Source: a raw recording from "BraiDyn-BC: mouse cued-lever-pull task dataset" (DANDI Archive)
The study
An open dataset of 25 mice trained over 15 sessions to pull a lever with the right forelimb within 1 s of a tone and hold it for water, with wide-field cortical imaging, to relate cortex-wide activity to movement and learning.

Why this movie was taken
One of many task sessions, not chosen for its content. Awake, head-fixed female VG1-GC#122 (VGluT1-Cre::Ai162, 168 days), training day 10. GCaMP6s in excitatory neurons reports population calcium, not single cells, through intact skull. Olfactory bulbs top, visual cortex bottom, left hemisphere left. Left panel: blue-excited fluorescence. Right panel: blue minus violet dF/F, blood flow partly corrected, brighter = more active, baseline each pixel's 25th percentile in this clip, -6.9% black to +39.0% white. 0-59.4 s, 199 frames, 9 raw frames averaged into each (about 0.3 s). No spatial scale. Tone 3.8 s (successful pull), water 4.1 s. Pull bouts 0.0, 4.1-8.8, 11.9-12.6, 15.4, 16.6-17.2, 20.5-20.9, 22.2-23.0, 25.9-28.0, 29.4-29.7, 32.8-33.3, 37.2-37.7, 39.7, 41.8-42.2, 45.0-45.4, 48.5-49.6, 51.3-55.6, 56.6-59.1 s. Licks accompany many bouts; a load sensor recorded body movement. Averaging blurs fast events; some vessel signal remains.

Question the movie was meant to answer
Where and when does dorsal cortical activity change, if at all, around the tone, pulls, licks, reward and body movement?

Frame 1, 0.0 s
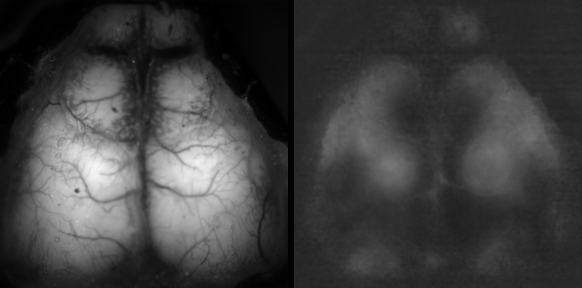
The dorsal cortex of this awake mouse is a sheet of connected areas: frontal motor regions behind the olfactory bulbs, limb and face somatosensory cortex further back and to the side, retrosplenial cortex along the midline, and visual cortex at the rear. Excitatory neurons here carry GCaMP6s, so calcium entering as they fire raises fluorescence; each point pools many cell bodies and their processes, and the indicator's slow decay outlasts the spikes. Pulling a lever with the right forelimb should engage left motor and forelimb sensory cortex through crossed pathways, while licking and postural movement typically recruit both hemispheres. The session asks how the tone, pull and water reward change these patterns in a mouse with ten days of training.

The cortex is already moderately active, coinciding with a pull bout logged at 0.0 s. Activity is raised in paired patches, probably limb somatosensory cortex, and in bands reaching forward along the lateral frontal cortex, while medial frontal and retrosplenial cortex stay near baseline. The left patch has a slightly brighter core, but the near symmetry means that right-paw drive alone is not enough. No lick is logged and the load sensor averages only 0.4 of the session mean over the first 2 s, so bracing of the other limb or movement just before the clip is likelier than vigorous body movement. Faint posterior patches may be visual cortex; the thin midline branches follow vessels and probably reflect residual blood signal.

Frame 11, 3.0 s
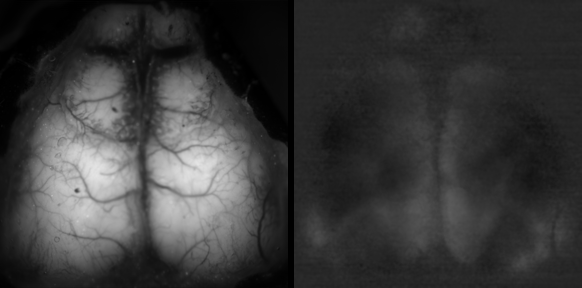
The sensorimotor network disengages after the opening pull, and midline cortex then takes over before any tone sounds. Both limb patches and the lateral frontal bands fade together, nearly gone by 0.9 s and lost by 1.5 s. This decay probably combines falling firing with GCaMP6s's slow calcium unbinding; the left core outlasts its surroundings slightly, as expected if the right forelimb drove it. The posterior, probably visual, patches persist to 0.9 s.

From about 2.1 s, retrosplenial cortex and a medial strip running forward brighten in both hemispheres, peaking near 2.4 s, while lateral sensorimotor and posterior visual areas sink below baseline. By 3.0 s this contrast has softened. No pull is logged here, and in other mouse studies retrosplenial and sensorimotor networks often alternate during quiet wakefulness, so this is probably an internally generated switch. Delayed blood flow after movement could deepen the lateral dip. Tone and reward cannot explain it, as both come later.

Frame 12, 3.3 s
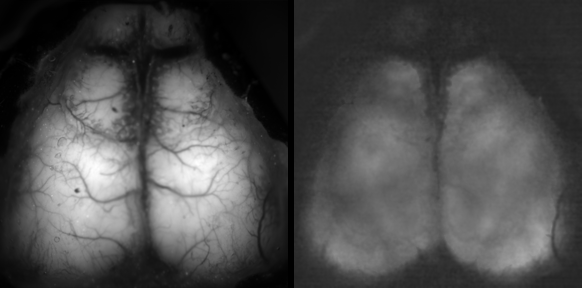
Almost the whole dorsal cortex activates at once in both hemispheres, replacing the midline-versus-lateral pattern within a single averaged frame (about 0.3 s). Excitatory populations brighten most in posterior and posterolateral cortex, probably visual areas and more on the right, with further peaks at the medial frontal poles (probably secondary motor cortex) and in the limb sensorimotor patches. Retrosplenial cortex rises too, but no longer stands out.

The olfactory bulbs barely change, which argues against a lamp fluctuation, and a jump this fast and broad is more likely calcium than slow blood flow.

The tone at 3.8 s and the pull and water at about 4.1 s come later, so none of them caused it. The lick sensor, however, is touched from 3.5 s, within this frame's averaging window, so the mouse was probably starting a spontaneous lick or face movement, perhaps with an arousal surge, which drives similar cortex-wide activation in other mice. An unlogged sensory event remains possible. The near symmetry of the limb patches gives no sign of right-forelimb-specific preparation.

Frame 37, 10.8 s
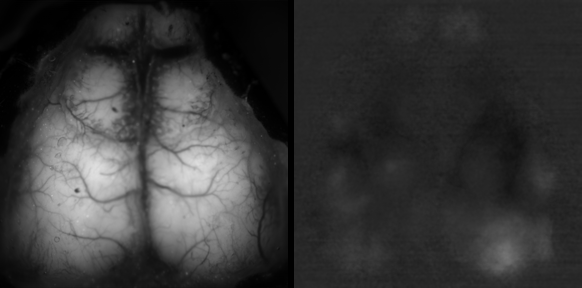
The tone, pull and water trial turns the diffuse activation into a strong sensorimotor response that lasts as long as the lever bout, but the response is already building beforehand. The left limb patch leads the right by 3.6 s, before the 4.1 s pull and while the mouse is licking (3.5-3.9 s). At 4.5 s nearly all dorsal cortex is active and the left patch far exceeds the right (at least 39% against 30%), the crossed bias expected for a right-forelimb pull. Tone, pull and reward fall too close together, on top of this earlier surge, to separate here.

By 5.7 s visual and medial areas have receded, leaving frontal bands and two nearly matched limb patches. Logged licks (4.7-8.0 s) and body movement up to twice the session average fit licking and posture as sustaining drives. The patches weaken by 7.2 s, but the left one spreads anterolaterally again at 8.4 s, suggesting renewed forelimb or face drive rather than indicator decay alone. After the bout ends at 8.8 s both fade, and by 10.8 s right sensorimotor cortex is below baseline, perhaps partly from delayed blood flow.

The right olfactory bulb stays raised until about 10.2 s, perhaps reflecting sniffing or blood signal. Right posterior, probably visual, cortex then dominates, with no logged cause.

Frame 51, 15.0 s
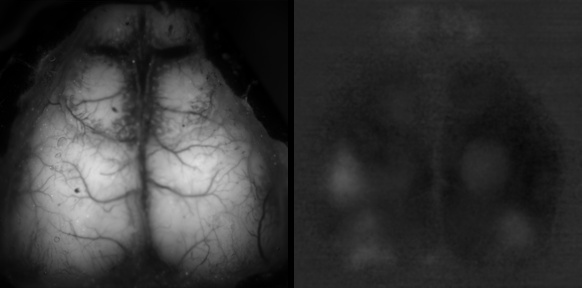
A pull with no tone or reward logged again recruits sensorimotor cortex in both hemispheres, but now the right side leads. During the 11.9-12.6 s bout, limb patches and lateral frontal bands that lay below baseline at 11.4 s rise together. The right limb patch is stronger and brightest at 12.9 s, just after the bout. A right-forelimb pull alone should favour the left. The mouse licks from 11.9 to 12.4 s and body movement averages 1.4 times the session mean, so licking, left-limb bracing or a postural shift probably contributes. The weaker, narrower response than at 4.5 s fits the absence of tone and reward, though movement size may differ.

Firing then appears to subside: the frontal bands linger to 14.4 s, and by 15.0 s the round right limb patch remains only faintly, with weak posterior spots, in otherwise suppressed cortex. The midline line at 13.5 s probably reflects vessel signal.

A left lateral patch, possibly whisker (barrel) cortex, lights up at 11.4 s, joined by its right partner at 11.7 s, and alone at 14.7-15.0 s, each shortly before a pull. Whisking or preparatory movement could explain this, but similar lateral activity at 10.5 s, on the right, was not followed by a pull for over a second, so no link is established.

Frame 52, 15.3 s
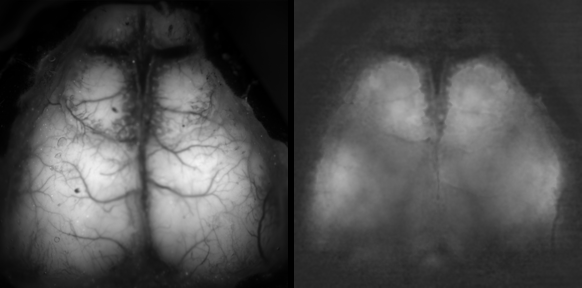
Frontal motor cortex and lateral somatosensory cortex switch on together in both hemispheres, ending the suppression within one averaged frame. GCaMP6s rises by almost 20% across the frontal poles, probably primary and secondary motor cortex, and the isolated left lateral patch widens as a matching right patch joins it. If these are whisker or face areas, bilateral whisking with a motor command is a likely source. The round right limb patch no longer stands out, and posterior cortex hardly changes, unlike the visually weighted surge at 3.3 s.

The 15.4 s pull falls inside this frame's averaging window, so preparation cannot be told from execution, and the near symmetry suggests arousal or bilateral face movement more than right-forelimb drive. No lick is logged, and body movement averages only 0.4 of the session mean from 14 to 16 s, so vigorous whole-body movement is unlikely. No tone or reward is logged, so neither is needed for such broad activation. The speed, and vessels that stay darker than the tissue, favour calcium over blood flow; the flat posterior cortex and olfactory bulbs leave room for only a small non-neural offset.

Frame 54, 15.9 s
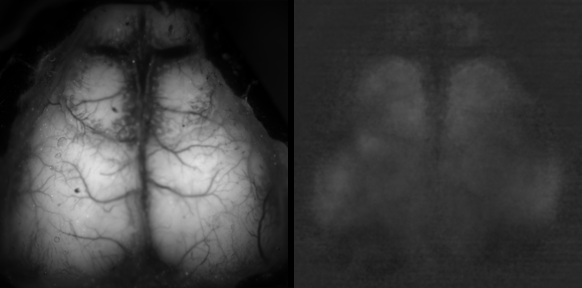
The broad activation collapses soon after the brief 15.4 s pull, showing that the cortex does not hold this state as it did through the longer rewarded bout. At 15.6 s the frontal motor areas stay high while the lateral patches, probably whisker or face cortex, weaken, the left somewhat more, and posterior visual cortex slips back to about baseline. By 15.9 s only faint frontal and lateral activity remains in both hemispheres, consistent with falling excitatory drive.

A small left focus, probably forelimb sensorimotor cortex, now stands out with no clear right counterpart. Sensory feedback from the right paw could explain it, but it is weak and seen in one frame.

About three quarters of the cortex-wide mean signal disappears within about 0.3 s, faster than expected for GCaMP6s, whose decay resembles that of an indicator with an in vivo half-decay near 0.6 s (PMC4846379). A lamp or movement offset is an unlikely reason, because visual cortex and the olfactory bulbs do not share the drop. Firing probably stops abruptly, and blood arriving just behind it, incompletely corrected, may absorb light and steepen the fall.

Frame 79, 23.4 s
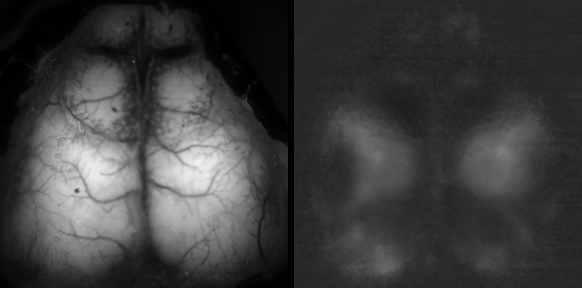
Sensorimotor cortex cycles with the lever: both hemispheres engage during the 16.6-17.2 s bout, fall silent, then re-engage for the next two. At 17.1 s the right limb patch leads again, so right-paw drive alone still cannot explain the pattern; licks accompany this bout. The lateral patches, probably whisker cortex, lie at or below baseline at its start, so they need not be active during a pull.

As the limb patches go silent, right posterior cortex activates at 18.3 s, as at 10.8 s, again after a bout. At 18.6 s medial frontal and lateral cortex light up with it on both sides. This is a weaker, partial version of the frontal-lateral state of 15.3 s, now with no pull or lick within about a second, so that state does not require the lever. Whisking or an internal shift could cause it.

By 19.5 s most of the cortex is deeply suppressed, probably from reduced firing in a quieter state (body movement 0.3 of the session mean) plus delayed blood flow. At 21.0 s, just after the 20.5-20.9 s bout, broad activity returns with a modest left lateral bias, then narrows by 22.2 s to two limb patches while medial frontal cortex dips. These patches persist at 23.4 s, after the bout ends at 23.0 s. Body movement is then about twice the session average, consistent with continuing postural drive; posterior, probably visual, cortex joins, more on the left.

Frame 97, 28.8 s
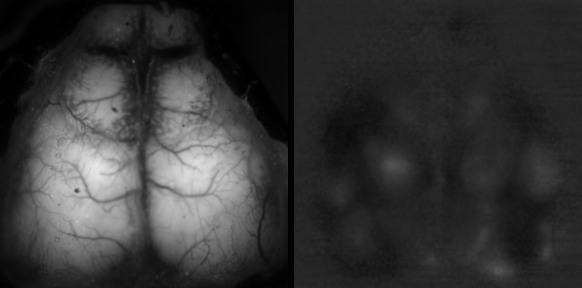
The cortex alternates between a visual state during the pause and a sensorimotor state during the pull. By 24.3 s both limb patches have switched off, while left posterior, probably visual, cortex strengthens, peaking around 25.2-25.8 s; its right partner joins later and more weakly. The mouse is nearly still then (body movement 0.2 of the session mean), so a right-field visual input or an internal state change could explain this. Because the left now leads, the post-bout posterior events at 10.8 and 18.3 s are not tied to the right hemisphere.

Within a few tenths of a second of the 25.9 s pull onset, excitatory activity rises across frontal, lateral and limb cortex. Licks are logged from 26.0 to 26.7 s, so lick and pull drive cannot be separated. The limb territories keep climbing to about 27.3 s and become the clearest feature as visual cortex declines, so sustained paw contact or posture probably adds to the drive at onset. The frontal bands fade by 27.9 s.

At 28.8 s, after the bout, a left forelimb focus outlasts the right patch. This resembles 15.9 s and supports right-paw feedback, although slow decay or preparation for the 29.4 s pull is possible.

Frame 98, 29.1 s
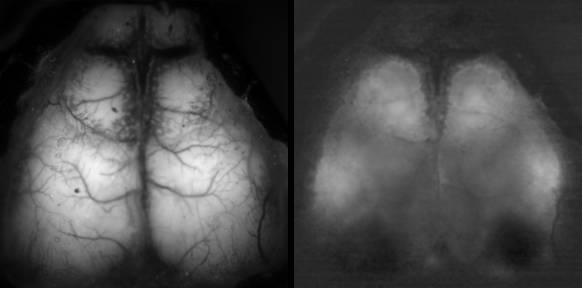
Frontal motor and lateral somatosensory cortex switch on together in both hemispheres just before the logged 29.4 s pull, in nearly the same pattern as at 15.3 s. Within one averaged frame, excitatory activity fills the frontal poles, probably primary and secondary motor cortex, and two lateral patches, probably whisker or face cortex, that were only faint at 28.8 s. Retrosplenial and central limb cortex rise less, and posterior visual cortex stays low, darkest on the right.

The recurrence suggests a repeatable state around short pulls, perhaps a motor command with whisking or orofacial movement; a single lick follows at 29.5 s. The averaging window ends as the pull is logged, so preparation and early, undetected movement cannot be separated, and no tone or reward is logged here.

The left forelimb focus no longer stands out, which weakens the idea that it was preparing this pull. The near symmetry favours arousal or bilateral face movement; the load sensor averages only 0.5 of the session mean from 28 to 30 s, so strong body-wide movement is unlikely. Visual cortex does not rise, so a non-neural offset can add only a little to this response.

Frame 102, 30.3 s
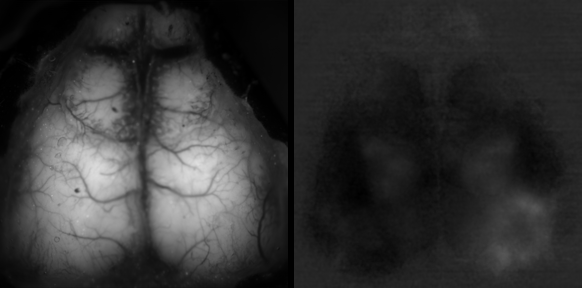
The frontal-lateral state around the short 29.4-29.7 s pull collapses and leaves limb cortex, then right posterior cortex, as the most active areas. At 29.4 s frontal motor areas stay high while the lateral, probably whisker or face, patches already weaken. By 29.7 s this state is failing and both limb patches become visible; at 30.0 s they stand nearly alone, the right brighter. They are not newly recruited: limb cortex was more active at 29.1-29.4 s and simply declines more slowly than its neighbours. Right-paw or postural feedback could prolong it, but body movement is low and the right lead weakens the idea that right-paw feedback dominates after pulls.

By 30.3 s limb activity is fading and lateral cortex lies below baseline. The right posterior area, darkest at 29.1-29.4 s, now activates in a ring around a dimmer centre, perhaps visual areas bordering primary visual cortex. This third right-sided event after a bout reopens a right bias, with visual input or rebound from suppression possible.

The collapse is again rapid, but right visual cortex rises as frontal cortex falls, so a shared non-neural offset cannot explain it; the midline brightening at 29.4 s probably reflects vessels or movement.

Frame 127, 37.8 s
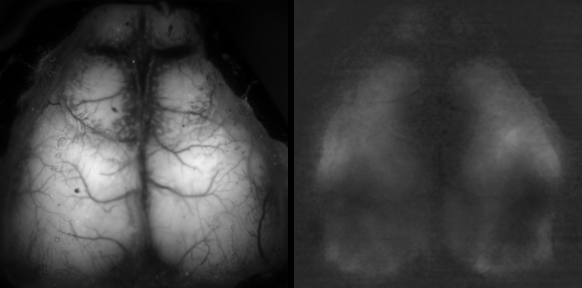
The cortex twice swings from a midline-posterior state to a sensorimotor state around short pulls. After bilateral visual activity at 31.5 s, right stronger, retrosplenial, medial frontal and posterior cortex are active while lateral sensorimotor cortex is deeply suppressed, much as at 2.4 s; this lasts from about 32.1 to 32.7 s, with body movement below the session average. During the 32.8-33.3 s bout almost the whole cortex then rises: retrosplenial cortex peaks at 33.0 s with right visual cortex, and limb cortex follows at 33.3-33.6 s. Two round limb patches stand out at 34.2 s, the right larger. They fade by 35.4 s, leaving weak lateral, probably whisker, patches.

At 36.3 s visual cortex activates strongly in both hemispheres with the medial strip, again sparing a sensorimotor band. Frontal and lateral sensorimotor areas rise during the next bout, and by 37.8 s, just after it, they have taken over, with a right-sided peak, as midline cortex sinks. Network competition or changing arousal could drive these switches; sharp vessel edges at 36.3 s suggest some blood or motion signal.

The midline-led rise of the 32.8 s pull means the frontal-lateral state at 15.3 and 29.1 s does not accompany every short pull.

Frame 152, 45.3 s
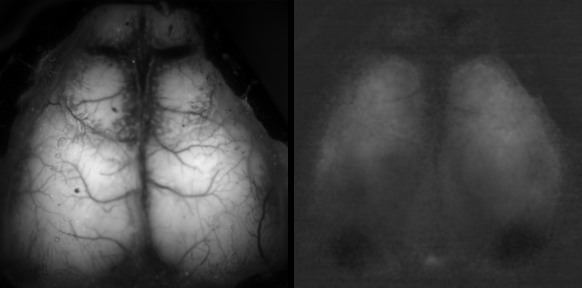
Visual and limb cortex trade places around the 41.8-42.2 s pull. The brief 39.7 s pull is followed at 40.2 s by only two weak limb foci, so a pull need not recruit limb cortex strongly. At 41.4 s both visual areas, probably including primary visual cortex, activate strongly, the right more, with retrosplenial cortex and the medial strip, while round limb territories lie well below baseline. Lateral, probably whisker, and frontal cortex rise by 42.0 s, and by 42.9 s visual activity has gone and the limb territories are active, the right more.

This opposition recalls 32.7 and 36.3 s, also shortly before pulls. Quiet rest giving way to movement could drive it, though residual blood signal may deepen the dips. Neither 39.0 nor 44.1 s shows it before the next pull, so it is not a consistent precursor.

At 44.1 s a right posterolateral focus, perhaps barrel or auditory cortex, outshines its left partner. From 44.4 to 45.0 s paired lateral patches and frontal motor cortex stand out over dim limb and visual cortex, a weaker repeat of the state at 15.3 and 29.1 s. It begins before the 45.0 s pull and the first lick at 45.1 s, so whisking, preparation or an internal shift is likelier than licking. The bout then adds limb cortex, more on the right, while the visual areas stay below baseline.

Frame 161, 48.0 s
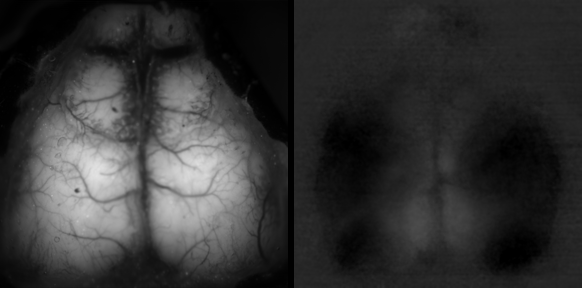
The cortex runs through a relay after the 45.0-45.4 s pull and ends in a retrosplenial state before the next one. At 45.6 s frontal activity recedes while both limb territories sharpen, the right stronger, again suggesting feedback or postural adjustment rather than right-paw drive alone. By 46.2 s these fade, and left posterior cortex activates around a dimmer centre, mirroring the right-sided ring at 30.3 s, so neither hemisphere owns this post-bout event. The right olfactory bulb rises too, perhaps from sniffing.

By 46.8 s paired lateral patches, probably whisker cortex, light up beside suppressed limb cortex. Medial frontal areas, probably secondary motor cortex, join at 47.1 s. With no pull logged, whisking or exploratory sniffing could link these areas, though the bulb has already dimmed.

By 48.0 s lateral sensorimotor and visual cortex lie deeply below baseline and only retrosplenial cortex stays active, closer to 2.4 s than 32.7 s, when visual cortex was active. Quiet-state network switching is likely, with delayed blood flow probably deepening the suppression.

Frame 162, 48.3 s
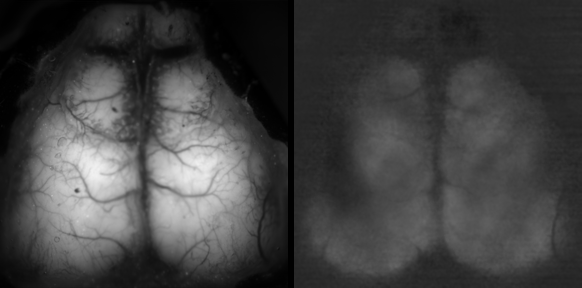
Almost the whole dorsal cortex activates together as the 48.5 s pull begins, ending the retrosplenial-only state within one averaged frame. Excitatory populations rise most in the places just suppressed: posterior, probably visual, cortex and the sensorimotor areas. Frontal motor cortex joins in both hemispheres, while retrosplenial cortex rises only modestly and no longer stands out. The left limb territory is brighter around a dimmer centre, and left lateral, probably whisker or face, cortex stays low while the right recovers more.

This resembles 3.3 s, which also followed a retrosplenial state, more than the frontal-lateral state at 15.3 and 29.1 s, when visual cortex stayed low. The averaging window includes the pull onset, so preparation cannot be separated from movement, but no lick is logged yet. An arousal surge or body movement releasing the cortex from quiet suppression is a likely source: the load signal climbs from 0.3 of the session mean before 48 s to 1.4 after it. The absence of a clear left bias gives no sign of right-forelimb-specific drive. The olfactory bulbs hardly change, favouring calcium over an illumination shift.

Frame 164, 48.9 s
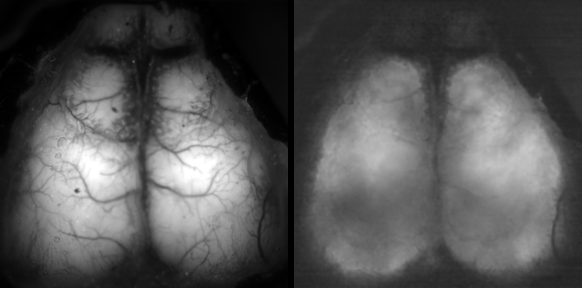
The cortex-wide activation turns into a strong sensorimotor response as the 48.5-49.6 s pull gets under way. At 48.6 s the left limb territory forms a compact, bright focus, while right activity is spread across frontal, limb and lateral, probably whisker or face, cortex. The left focus fits crossed drive or paw feedback from the right forelimb; the broader right response suggests that whisking or bracing also contributes. Licking is a less likely source, because no lick is logged until 49.3 s.

By 48.9 s excitatory activity has spread on both sides, filling the right limb territory and the left lateral cortex that lagged at 48.3 s, while the left focus loses its sharp peak. Posterior cortex, which helped lead the surge, is now overtaken: it stays active along its rear rim, but a patch in front, probably anterior visual or parietal cortex, remains dimmer, more so on the left.

No tone or reward is logged here, so this strong a response does not require them. The olfactory bulbs rise only slightly, so any non-neural offset is probably small.

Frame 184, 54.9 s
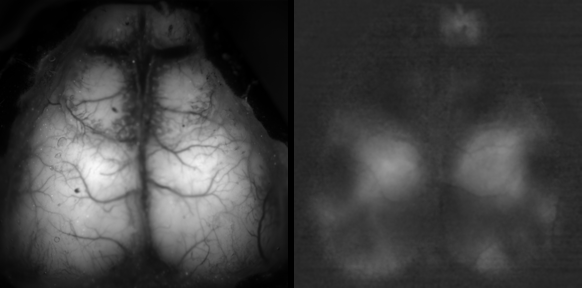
The surge peaks at about 49.5 s, as the first bout ends, and a second, longer pull then narrows it to limb cortex. At 49.8 s both limb territories and lateral, probably whisker or face, cortex are still intensely active, with the right limb core strongest. This reverses the brief left lead at 48.6 s and suggests bracing or whole-body movement beyond right-paw drive; body movement is climbing towards more than twice the session average.

Frontal activity recedes by 51.0 s while left posterior, probably visual, cortex strengthens, reaching about 29% at 51.3 s, twice its right partner. Soon after the 51.3 s pull begins, the frontal poles partly re-engage, mostly on the right, and right limb activity spreads posterolaterally. By 54.0 s frontal cortex is quiet and lateral patches lie close to baseline, yet both limb territories persist to 54.9 s, with a brighter left core. The bout lasts until 55.6 s and the load sensor averages 2.9 times the session mean from 54 s, so paw and postural feedback probably maintain them; a continued hold need not keep frontal cortex broadly active, nor require reward.

The midline flash at 52.8 s is probably vessel or motion signal. The right olfactory bulb also rises, as during the long rewarded bout, perhaps with sniffing.

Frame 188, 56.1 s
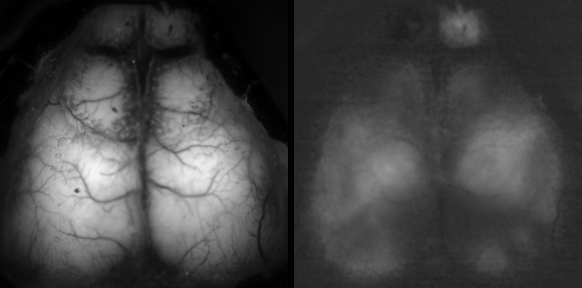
The sensorimotor cortex does not disengage when the long pull ends at 55.6 s. Instead, it recruits its lateral and frontal neighbours before the next pull at 56.6 s. Both limb territories persist with only slight dimming through 55.8 s, consistent with continued posture or paw contact plus slow GCaMP6s decay. By 56.1 s, excitatory activity fills the lateral, probably whisker or face, cortex on both sides, which had been the low gap beside each limb patch, and weakly re-engages the medial frontal areas. The left limb core still stands out, but its surroundings now blend into this broader activation.

This partly resembles the frontal-lateral state at 15.3 and 29.1 s and again falls about half a second before a pull. Whisking, licking or preparation for the next movement could drive it. Posterior cortex changes little, so this is not a cortex-wide surge.

The right olfactory bulb keeps brightening while the left dips slightly; that one-sidedness argues against simple sniffing and leaves a blood or optical contribution possible. The midline flash at 55.5 s reverses by 55.8 s, as expected for vessels or motion.

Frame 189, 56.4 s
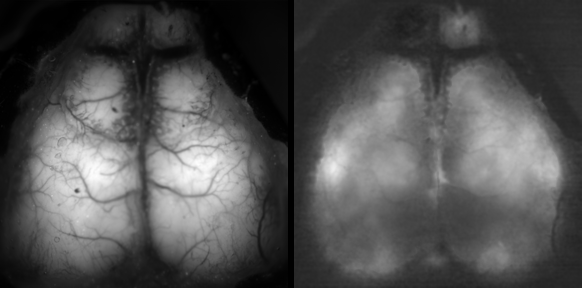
Frontal motor and lateral somatosensory cortex now switch on strongly around the onset of the 56.6 s pull, completing the recruitment that began weakly at 56.1 s. Within one averaged frame, excitatory activity fills both frontal poles, probably primary and secondary motor cortex, and runs back along the lateral margin. It peaks in a far-lateral left focus, probably face or whisker cortex, with a weaker right counterpart. The left limb core rises little and loses its prominence, so the added drive is not centred on the paw area. Licks are logged from 56.6 s, so orofacial movement with a motor command fits better.

The pattern partly resembles 15.3 and 29.1 s, but it adds limb activity already under way and a peak further to the side. Weaker versions also occurred without any pull, at 18.6 and 47.1 s, so the state is not specific to the lever, and this frame's averaging window includes the pull onset. Posterior cortex brightens modestly, more on the right, but the band behind the limb areas stays low.

A slight lift beyond the cortex, a midline flash and sharper vessel edges suggest that motion or an optical offset inflates the rise, but not its regional pattern.

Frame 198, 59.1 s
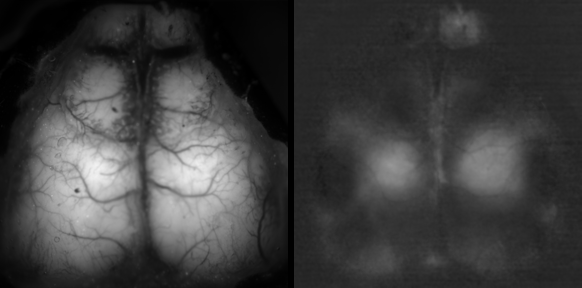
The frontal-lateral state peaks early in the 56.6-59.1 s pull, then gives way to sustained limb activity while the lever bout continues. At 57.0 s, excitatory activity is strongest in far-lateral, probably face or whisker, cortex on both sides, with the frontal poles and left rear visual cortex also raised. All three have receded by 58.2 s, and by 58.8 s two limb territories stand nearly alone, the right larger. They dim only slightly by 59.1 s, as lateral cortex falls to about baseline.

This repeats the narrowing during the 51.3-55.6 s pull. Licks are logged only from 56.6 to 56.9 s, which fits a brief orofacial phase, whereas the load sensor stays at about 2.5 times the session mean, so continuing body movement and paw feedback probably hold the limb areas active. The round territories lie close enough to the midline that they may include hindlimb and trunk cortex, which would explain why a right-forelimb pull rarely gives a left bias.

The fade takes over a second, closer to GCaMP6s decay than the collapses at 15.9 and 30.3 s. The right olfactory bulb stays raised throughout, so it does not track this cortical switch.

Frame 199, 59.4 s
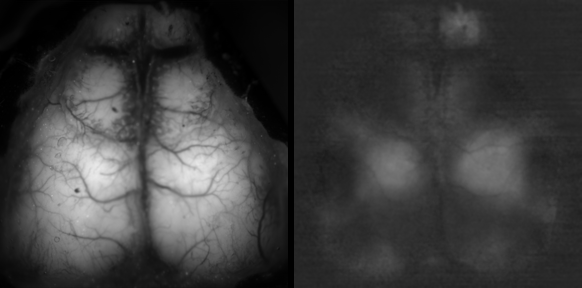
The limb cortex begins to disengage as the last pull ends at 59.1 s, but it does so gradually and no other network replaces it yet. Both limb territories dim by about a fifth while keeping their outlines, and the left loses its brighter core. Falling paw drive with slow GCaMP6s decay would explain this, although body movement, still 2.5 times the session mean over the last 2 s, may sustain some firing. Lateral, probably whisker or face, cortex stays near or below baseline, and posterior cortex remains only weakly active. The midline streak vanishes while its neighbours barely change, as expected for vessel or motion signal, and the right olfactory bulb stays raised.

Over this clip, most pulls accompany bilateral limb activity that outlasts many bouts, although the brief 39.7 s pull hardly did. Limb activity also rises and falls with the load sensor (correlation about 0.8 in 2 s bins), while frontal-lateral recruitment and a left bias occur only sometimes. Large surges also arose without tone or reward, so body movement and arousal probably shape much of the activity. With one rewarded trial, tone, pull, licking and water effects cannot be separated.

